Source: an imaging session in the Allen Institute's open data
# A motor cortex neuron wins a run of rewards at its resting level of activity, then fades

A mouse could earn water only when one chosen neuron in its motor cortex fired. It failed five times, succeeded on 27 of the next 30 trials, and then gradually lost control, finishing with 4 successes in 23. The opening looks like very fast learning. Yet at its best the neuron was about as active as it had been minutes earlier, when the mouse was resting and nothing was at stake.

What differed from rest was the company the bursts kept. At rest the neuron burst largely alone, in a still brain. Its rewarded bursts were the same size, but came with a surge in a third of the other recorded cells and with a small shift of the brain that suggests the mouse was moving. This account comes from one session in one mouse.

## The circuit and the task

Layer 2/3 of primary motor cortex is a network of excitatory and inhibitory cells that combines sensory input with signals from other motor areas and feeds the deeper output layers. In ordinary behaviour it is hard to know what any one of these cells contributes. A brain–computer interface fixes the answer by making reward depend on a single "conditioned neuron".

Daie and colleagues (2026, a bioRxiv preprint) describe the usual result of this task. Success improves over tens of trials, the conditioned neuron increases its activity more than its neighbours do, and local connections change. Their trial-by-trial analyses cover the first 40 trials. Most of the decline seen here came after that point.

The mouse was a head-fixed, eight-month-old female whose excitatory neurons made the calcium indicator GCaMP6s. Its earlier training is unknown. Thirty cells picked by the experimenter were imaged 125 micrometres deep, about 19 times a second. Activity is given as the percentage by which fluorescence exceeded a cell's own baseline. A "burst" is a calcium peak more than 150% above baseline, which presumably reflects a volley of spikes.

Each trial began with a water spout withdrawing and a tone sounding. Whenever the conditioned neuron was brighter than a threshold, the spout stepped towards the mouse, faster for brighter signals. Eleven steps within ten seconds brought it into reach, and a lick then released water. The next trial waited until the neuron had been below threshold for half a second. There were 81 trials in 19 minutes, and 43 were rewarded. The conditioned neuron's fluorescence alone accounts for the outcome of all 81.

Unusually, after every trial the rig delivered a pulse of blue light lasting about two seconds, during which the cells could not be seen. Before the task came three minutes of rest without pulses, then a minute and a half without trials, in which matching gaps in the images indicate pulses.

## Success came with a return to the resting level of activity

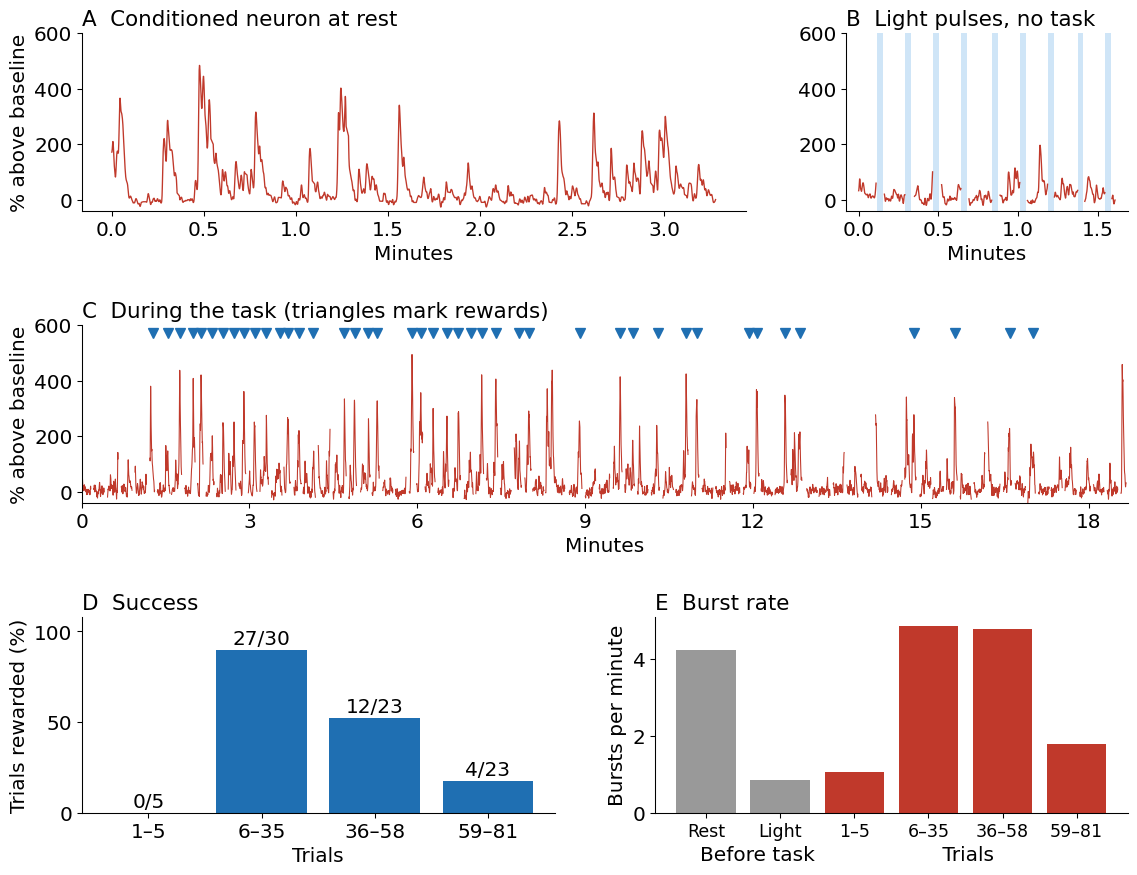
At rest the conditioned neuron was among the three most active cells. It burst 4.2 times a minute and averaged 61% above baseline (panel A). It then went quiet. Through the pulse-only period and the first five trials it burst about once a minute and averaged about 20%.

The first reward came from a fortunately timed event. A large burst peaked about 0.3 seconds before the sixth trial opened, too late to delay it, and its decaying tail carried the spout to the mouse. From then until trial 35, the best stretch in hindsight, the neuron burst 4.8 times a minute and averaged 63%. The other 29 cells barely changed on average, going from 34% to 37%. The experimenter had eased the threshold by the fourth trial, but the first five trials would all have failed under the easier setting too.

Measured against the opening trials, the neuron tripled its activity. Measured against rest, it gained almost nothing. Its resting activity, fed through the same rule, would have won about 70% of trials, or 60% if each had to begin with the neuron quiet, compared with the 90% achieved. Bursts may therefore have been better timed in the task, but three minutes of rest is too short to be sure. Successful trials never became faster. They took a median of 4.9 seconds, with no trend across the session.

The abrupt recovery probably reflects renewed drive to a cell that could already do what was needed. Early rewards may have roused the mouse or prompted it to repeat an action. No new synaptic strength is required to explain it. One caution is that conditioned neurons are chosen for being active, so the resting period may have caught this one at a high point.

## The bursts dwindled while the mouse still wanted water

Success fell from 90% to 52% in trials 36–58 and to 17% in trials 59–81 (panel D), although the threshold was eased twice more. In the middle stretch the neuron burst about as often as before, and its bursts were not reliably smaller. About a quarter of them fell between trials, where they could not move the spout, against at most one burst in the successful run. Most of these few stray bursts followed a miss, so they could be a result of failure as much as a cause. In the last stretch the bursts became rare, at 1.8 a minute, and mean activity was half its earlier level.

The mouse kept collecting its water. It licked every time the spout arrived, typically within 0.12 seconds during the successful run and 0.17 seconds at the end. It made about 16 licks in the first two seconds throughout. The other cells held their overall average activity. The estimated focal plane drifted by less than a micrometre, and the rig tracked a sideways drift of about three.

Fading fluorescence explains a minority of the loss. The neuron's baseline dimmed by 12%, which matters when a threshold is set in absolute brightness. Restoring that brightness would have raised the last stretch from 4 successes to about 8 of 23, still far from 90%. The neuron also remained capable of large events, and one of its largest came after the final trial.

The likeliest explanation is that the input which triggered the bursts arrived less often. Mice in other tasks drift between engaged and disengaged states lasting minutes (Hulsey and colleagues, 2024), and a mouse can be willing to drink while no longer willing to work. This one did not simply fall still, however. Shifts of the brain, a sign of body movement, appeared in about a quarter of measurements in the last stretch.

## The same burst occurred alone or in company

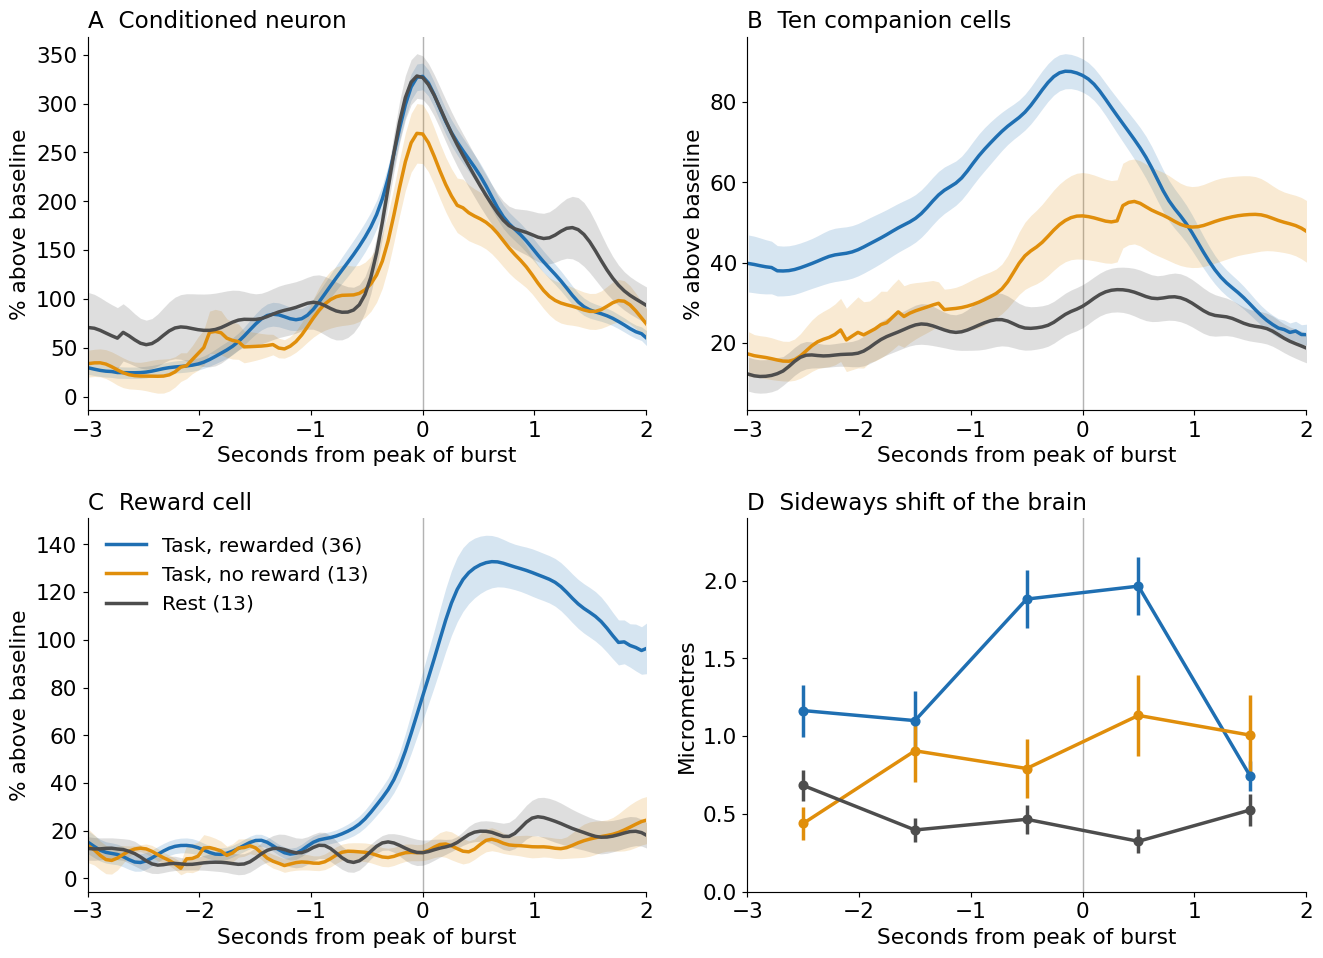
The figure compares bursts in three settings. Shading and bars show standard errors, and the numbers in the key are burst counts. Rewarded and resting bursts were practically the same height, with medians of 295% and 312% (panel A). The circuit around them differed.

Ten of the 29 other cells were reliably active in the second before reward, and nine of these showed it clearly in both odd and even rewards. Around rewarded bursts, these ten companions averaged 80% above baseline, against their usual 36% in the task. Around resting bursts they rose only slightly, to 26% against their usual 19% at rest (panel B), and no single cell was reliably recruited.

Company was not reserved for winning bursts. Around the 13 task bursts that fell well away from any reward, the companions climbed from about 20% to a peak of about 50%. Several of these bursts had as much company as rewarded ones, and several had none. The companions also rose and fell with success. They averaged 36% in the opening trials, 47% in the successful run and 32% at the end, while the remaining 19 cells hardly changed.

Brain motion also differed between settings (panel D). During rewarded bursts the tissue shifted sideways by a median of 2 micrometres, and during unrewarded ones by about half that. Shifts above 1.5 micrometres appeared in 67% of measurements taken at rewarded bursts and in 19% of those taken away from bursts. They appeared in none of the 13 taken at resting bursts. Body movement was not measured directly, but it is the probable source. It may include the start of licking, which coincided with the peak of rewarded bursts.

The shifts are unlikely to have created the bursts optically. Full-sized bursts occurred without them, and nearly half of the large shifts occurred while the neuron was quiet. The companions need more caution, because each cell's signal includes light from surrounding axons and dendrites. Five of the ten still stand out once the signal shared across the field is discounted.

The neuron therefore does not need this group in order to burst, and its bursts do not by themselves ignite the group. A plausible reading is that many task bursts share a movement-related input with the companions. The direction of cause is open. The mouse may move in order to drive the neuron, or it may react to the approaching spout and so prolong a burst already begun.

There is little sign that the partnership was learned in this session. The neuron's correlation with its companions, most of it shared with the whole field, was 0.30 at rest and 0.42 in the task. It was already 0.45 in the pulse-only period, before the first reward, though that period held only one burst. Across all pairs of cells, those that fluctuated together at rest tended to do so in the task (a correlation of 0.55 between the two patterns). The task seems to have used relationships that already existed.

## Some cells peak first, but barely foretell a burst

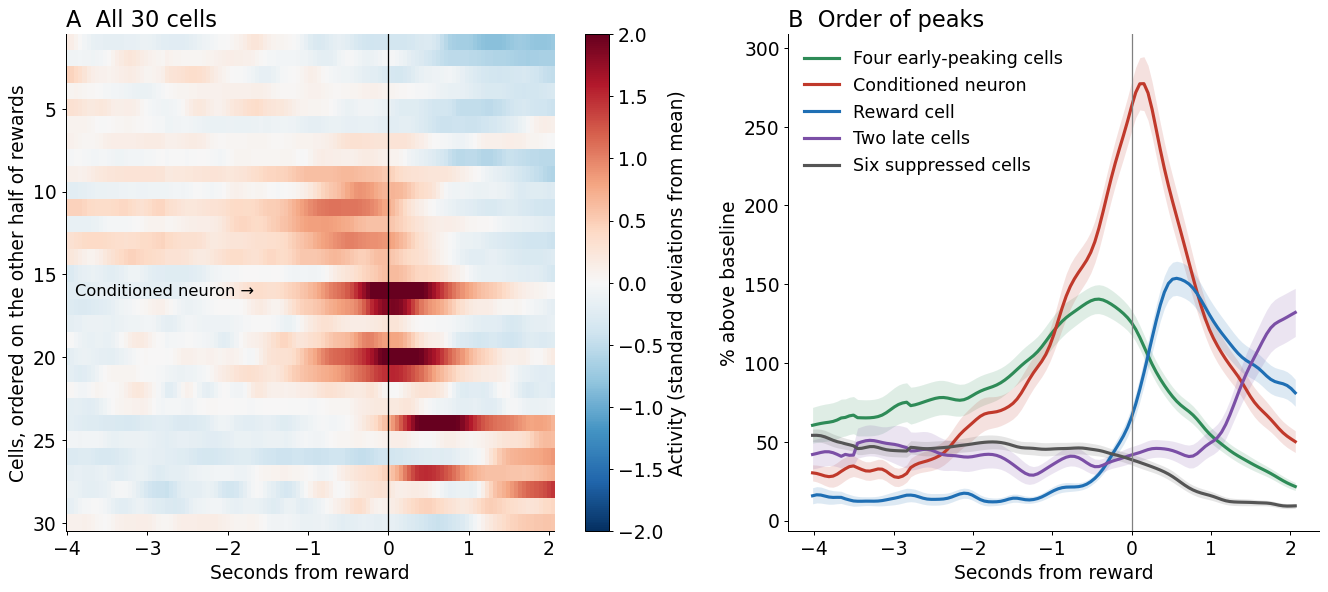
The cells peaked in a repeatable order around reward. Their peak times on one half of the rewards matched those on the other half, with a rank correlation of about 0.7. Four companions reached half their rise 1.1 to 1.7 seconds before the water and peaked 0.3 to 0.6 seconds before it. The conditioned neuron reached half its rise 0.7 seconds before the water and peaked 0.1 seconds after. Its final surge was steep enough that about 45% of the spout's travel took place in the last second.

The early cells look like a preparatory stage that passes activity on to the conditioned neuron. Daie and colleagues propose that learning reroutes preparatory activity, which in their case precedes the trial. Here, however, the early cells peaked first without clearly starting first. They and the conditioned neuron were both climbing about two seconds before reward (panel B). When the conditioned neuron was quiet, the other 29 cells gave at best a faint warning of whether it would burst within the next two seconds. They scored about 0.6 on held-out trials, where 0.5 is chance and 1 is perfect, at the edge of the range of shuffled data.

The spout had also typically taken three steps by two seconds before reward, so the early cells could have been responding to its approach. In the published task, a pole on the spout lets the whiskers feel it coming. The cells may instead follow a slowly building state, such as effort or anticipation, in which a burst may or may not occur.

## Drinking switches which cells are active

Once water arrived, the active population changed within about a second. Between one and two seconds after reward, 6 of the 29 cells were above their usual level and 6 were clearly below it, with several more dipping slightly. The six suppressed cells fell from 45% above baseline before reward to 10%, close to silence. Two other cells did not reach half their rise until about 1.4 seconds into drinking, and were still climbing when the light pulse hid them.

One cell marked the reward with particular reliability. It began to rise as the spout closed in, reached half height at about the first lick, and peaked half a second later. It exceeded 50% above baseline on 39 of 43 rewards. It did so after only 1 of the 13 unrewarded bursts, and it stayed nearly flat around resting bursts (panel C of the three-setting figure). It therefore follows what a burst achieves, and is not simply driven by the conditioned neuron.

Its response showed little habituation, averaging 140% over the first 15 rewards and 134% over the last 15. Lee and colleagues (2022) found that the reward responses of pyramidal cells in motor cortex habituate over a week of associative learning, so 19 minutes may be too short for that to show. This cell may be concerned with tongue movement or contact. Five to six seconds after reward it averaged 55% on the 13 trials in which the mouse was still licking briskly, and 14% on the 24 in which it had stopped. Some water may have remained, so licking and drinking cannot be fully separated. The suppressed cells may lose their drive when the mouse settles to drink, or may be inhibited by local interneurons, which were not imaged.

## The response to a new trial depends on the last one

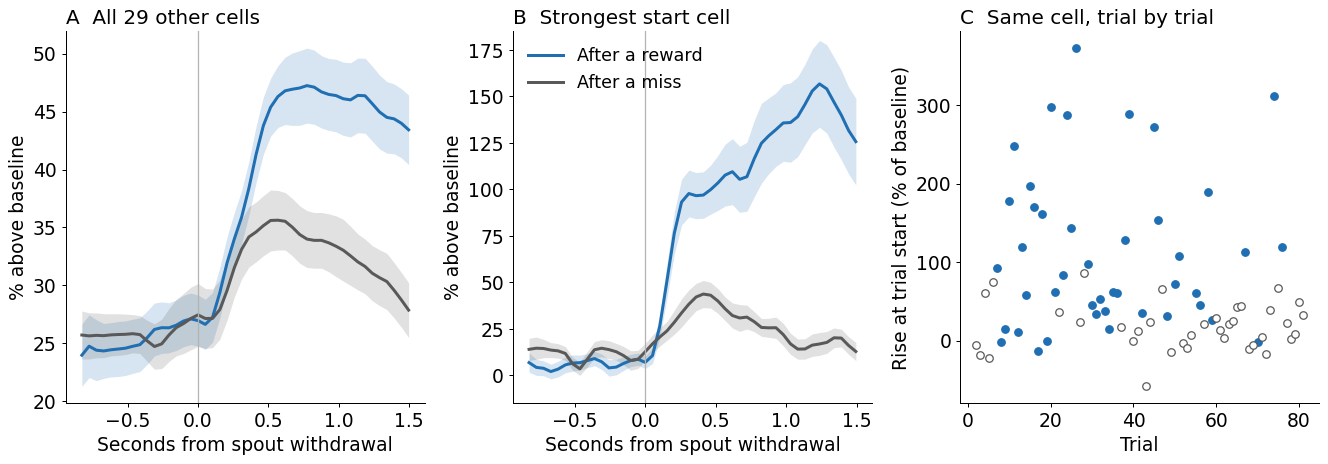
Twenty of the 29 cells brightened at the start of a trial. Only seven rose by more than 20 percentage points, and the smaller rises may be light from surrounding fibres. The size of the response depended on what had just happened. After a reward, the average rise across all 29 was 19 points. After a miss it was 8, from the same starting level (panel A). Twenty-two cells responded reliably after rewards, and only six after misses.

The strongest responder, one of the four early-peaking companions, rose by 112 points after a reward and by 18 after a miss. Averaged over all trials, it seems to learn and then forget: its response was near zero in the opening trials, 102 points in the successful run and 41 at the end. But on trials that followed a reward its average was constant, at 109, 120 and 114 points in the three later stretches, the last based on five trials. Its apparent plasticity came largely from the changing proportion of rewards.

The cause may be the spout. After a reward it withdraws the full distance from the mouth, whereas after a miss it retreats a shorter way from out of reach. This cell began rising about 0.15 seconds after withdrawal started, just as the tone began and so probably too early to be caused by it. Touch, or a movement in response to losing the spout, would explain that timing. A lingering memory of reward remains possible, since longer withdrawals after misses gave only slightly and unreliably larger responses.

The stronger response brought no evident benefit. The conditioned neuron rose only modestly at trial start, by 10 to 15 points. Once the session's downward trend is allowed for, one success did not make the next more likely.

## The blue light is an unresolved influence

The rig adjusted the pulses' length from trial to trial, so that they filled 16% of the time in every stretch of the session. The mouse had received two brain injections five months earlier, but the material is not recorded. A steady dose like this resembles the one-second-on, four-seconds-off schedule with which Widmer and colleagues (2022) switched on a light-sensitive inhibitor of CaMKII, an enzyme needed for synaptic plasticity. That this session had a similar purpose is only a guess.

The pulses left no detectable short-term trace. On missed trials, where drinking does not interfere, no cell's activity one to two seconds after a pulse differed reliably from its activity just before. The conditioned neuron was quiet when the pulses first began, while the other cells' average held up. However, its best run took place under the same dose. With no light-free trials for comparison, a slow contribution to the later decline can be neither shown nor excluded.

## What the session suggests

Two changes here resembled learning: the conditioned neuron tripled its activity, and another cell acquired a large response to the start of the trial. The first was a return to the resting level, though in different company, and the second tracked the previous trial's outcome. Meanwhile the responses that followed a reward stayed stable as performance collapsed. The simplest account is that an existing pattern of activity, probably tied to movement, was called up often for about six minutes and then less and less. Synapses may also have changed, but nothing measured in these 30 cells requires it.

